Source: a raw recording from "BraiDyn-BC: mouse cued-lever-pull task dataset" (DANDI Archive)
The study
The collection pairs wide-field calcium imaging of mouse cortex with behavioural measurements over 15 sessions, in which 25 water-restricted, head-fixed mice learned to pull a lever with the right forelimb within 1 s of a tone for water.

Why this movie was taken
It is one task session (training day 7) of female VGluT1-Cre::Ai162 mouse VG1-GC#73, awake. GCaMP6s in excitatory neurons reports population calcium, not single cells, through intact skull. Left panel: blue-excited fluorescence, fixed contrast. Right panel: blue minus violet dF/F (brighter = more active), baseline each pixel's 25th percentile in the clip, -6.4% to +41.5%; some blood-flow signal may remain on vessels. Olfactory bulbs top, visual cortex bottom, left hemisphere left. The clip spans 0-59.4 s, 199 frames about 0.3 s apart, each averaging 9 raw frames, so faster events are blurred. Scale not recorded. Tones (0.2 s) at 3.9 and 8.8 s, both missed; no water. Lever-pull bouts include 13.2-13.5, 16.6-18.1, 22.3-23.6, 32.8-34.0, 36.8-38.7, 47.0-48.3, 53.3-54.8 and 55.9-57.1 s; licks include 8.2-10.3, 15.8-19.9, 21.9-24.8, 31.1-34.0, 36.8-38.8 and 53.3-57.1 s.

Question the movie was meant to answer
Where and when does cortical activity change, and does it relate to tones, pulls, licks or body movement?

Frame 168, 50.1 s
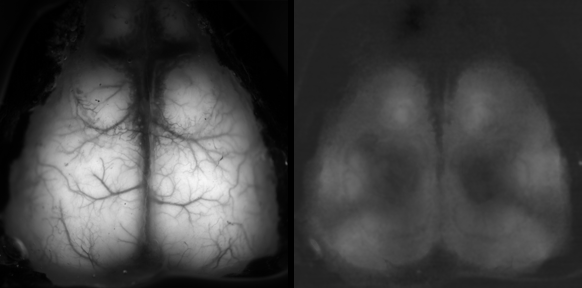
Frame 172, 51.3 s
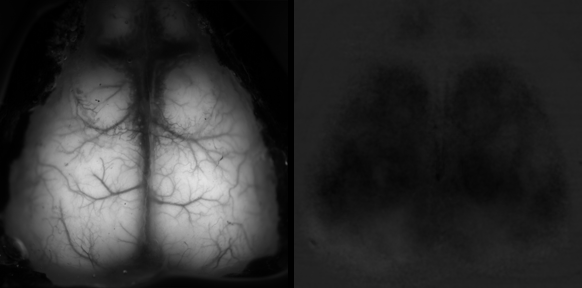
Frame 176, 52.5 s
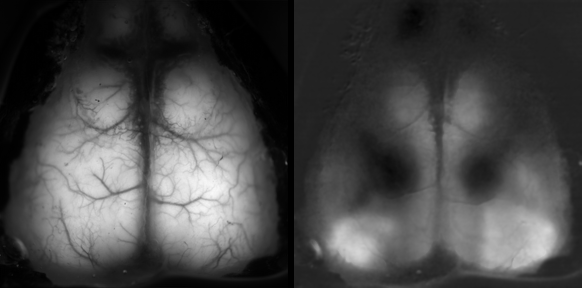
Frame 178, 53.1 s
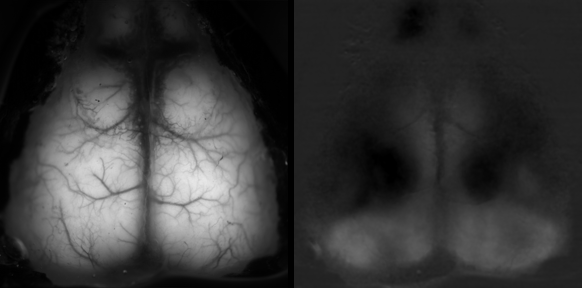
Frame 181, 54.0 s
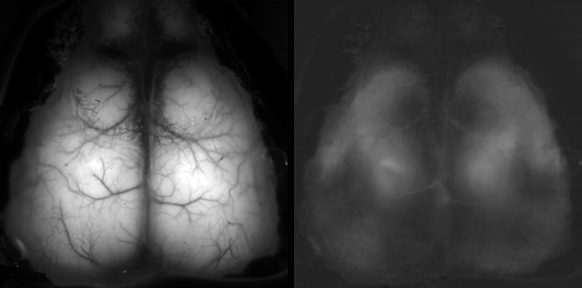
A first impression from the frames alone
The central patches act as a module that can be selectively switched off, then on, within about 1 s. At 50.1, 52.5, 53.1 and 59.4 s, and earlier at 3.3 s, two compact matched zones are dark or near baseline while cortex around them is active. Their position largely matches the patches that are strongest at 20.1 and 54.0 s. Between 53.1 s and 54.0 s they change from the darkest cortex to among the brightest as pulling and licking begin. A shared footprint for decrease and increase suggests one common, gated input, perhaps thalamic limb input that is withdrawn or actively inhibited during immobility. The footprint is seen; the mechanism is inference. The summary notes opposition between regions, but not that the off and on footprints may be the same module.

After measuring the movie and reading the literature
Body-sensing cortex patches track movement, not a switch
Two matching patches of mouse cortex, probably limb and trunk touch areas, brightened with body movement in all six one-minute clips from four mice and sometimes stayed dim in low-movement moments while other cortex was active, but nothing here shows a true on/off gate.

Tests the claim most needs could not be run: a touch map of the limbs, video of stillness, raw violet data and inhibitory-cell recordings. One that could went partly against it: without violet subtraction, the reader's dark moments are no longer among the darkest cortex.

Two mirror-image patches, in the position expected for limb and trunk somatosensory cortex, do swing quickly. They went from -5.2% at 53.1 s to +14.4% at 54.0 s, and rose similarly at least six other times that minute. Of the four dark moments examined, two are clear; at 50.1 and 59.4 s the patch is above its baseline and only dimmer than its neighbours.

The dark and bright zones of the best episode share 0.70 of their area, beyond a shift null. Choosing frames in one hemisphere and measuring in the other gives 0.93, against 0.04-0.29 for M2, vision, lateral frontal and barrel cortex; retrosplenial, mid-S1 and parietal discs reach 0.61-0.73, so this is not unique. Overlap with other bright events falls to 0.37, and it shrinks to about 0.2 without violet correction. Part of the sharing is expected because this is the most variable zone.

The stronger result is ordinary. With one fixed disc position, the patch relative to cortex follows body load in 6 of 6 movies from four mice, rho 0.51-0.88, barely beyond shifts in the resting movie. It leads five other regions in 5 of 6. After removing mean cortex the link is 0.28-0.78, and as low as 0.12 in blue alone. All 23 selective-dark episodes lie in bins below average load, but only 16 of 23 are below their clip's median, and three of five in this clip coincide with lever pulls. Immobility is therefore not established.

Could processing make it? The 1:1 subtraction and the 25th-percentile baseline create much of the sub-zero depth; nine-frame averaging hides fast timing; one-minute excerpts rich or poor in movement shift the baseline. Motion does not explain it: vessel shift is at most 0.15 px. The movement link survives in blue alone, rho 0.42-0.84.

I conclude that movement-graded activity, and its absence, explains most of the observation. What is seen is covariation and a partly shared outline. Thalamic withdrawal, gating or inhibition are untested. The source reports somatosensory activity tied to pulls. The nearest opened study, PMC7332290, ties hindlimb cortex to hindlimb movement. What is left as new is the occasional exclusion of this patch from activity elsewhere, small, correction-dependent and unexplained.

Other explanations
1. Actively inhibited or gated common input (about 8%). For: shared footprint and selective dips. Against: patch r 0.90 with mean cortex, blue at baseline rather than suppressed, no consistent bimodality. Excitatory GCaMP6s cannot separate inhibition from absent drive; untested.
2. Correction artefact for the selective dips (about 15% as main cause; likely for their sub-zero depth and for 50.1 and 59.4 s). For: overlap depends strongly on violet weight; implied violet trails blue by about 0.9 s, r -0.61; reader's episodes disappear from the blue-only darkest-10% test. Against: half weight retains 3.3, 50.1 and 52.5 s, a relative blue dip remains, and blue-only movement rho is 0.42-0.84 in all six movies.
3. Contrast with bright neighbours (visual flash at 52.5 s, M2 at 59.4 s): contributes, compatible with the best explanation.
4. Motion, splice or display (about 2%): vessel shift at most 0.15 px, gradual mirror-symmetric traces, L-R r 0.99.

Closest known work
Nearest: PMC7332290 (opened, passages). Same: hindlimb-cortex GCaMP covaries with video hindlimb movement in head-fixed mice. Differs: no matched dark/bright footprint in passages read.
PMC10120783 (opened, passages): S1 nodes most active in steady walking; on motorised stopping activity falls below rest, mostly in peripheral nodes. Differs: cortex-wide dip, treadmill.
PMC10592480 (opened, passages): frontal, lateral somatosensory and visual cortex fluctuate in quiet rest. Differs: correlation states.
PMC12293227 (opened, passages): locomotion effects in barrel cortex; not close.
PMC10097678, PMC5883328: search abstracts only, not opened.
Left as new: brief, relative exclusion of the central patch while other cortex is active, with a similar outline to its activation; correction-dependent and not found in the passages read.

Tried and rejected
Blue-only footprint: fails for all four off maps. Stillness as the proved trigger: rejected, 3 of 5 main-clip episodes coincide with pulls. Pull as sole trigger: rejected; after pulls at 53.3 s the patch goes 3.6 to 17.0 but at 50.1 s 2.7 to 0.2 and at 40.5 s 18.1 to 8.8, and it rises without a listed pull at 3.6-4.8 and 7.8-9.0 s. High-variance explanation: partly true, high-SD zone overlaps off map 0.59 and on map 0.74, but M2, vision and barrel do not share footprints. Disc tuning: a check discs were placed from movement maps; rerun with fixed discs. A check blue values for other movies used the main clip's intensity range; a check uses each movie's own. A check output was truncated; nulls rerun in a check. Not runnable: touch map, video stillness, raw violet, interneurons.

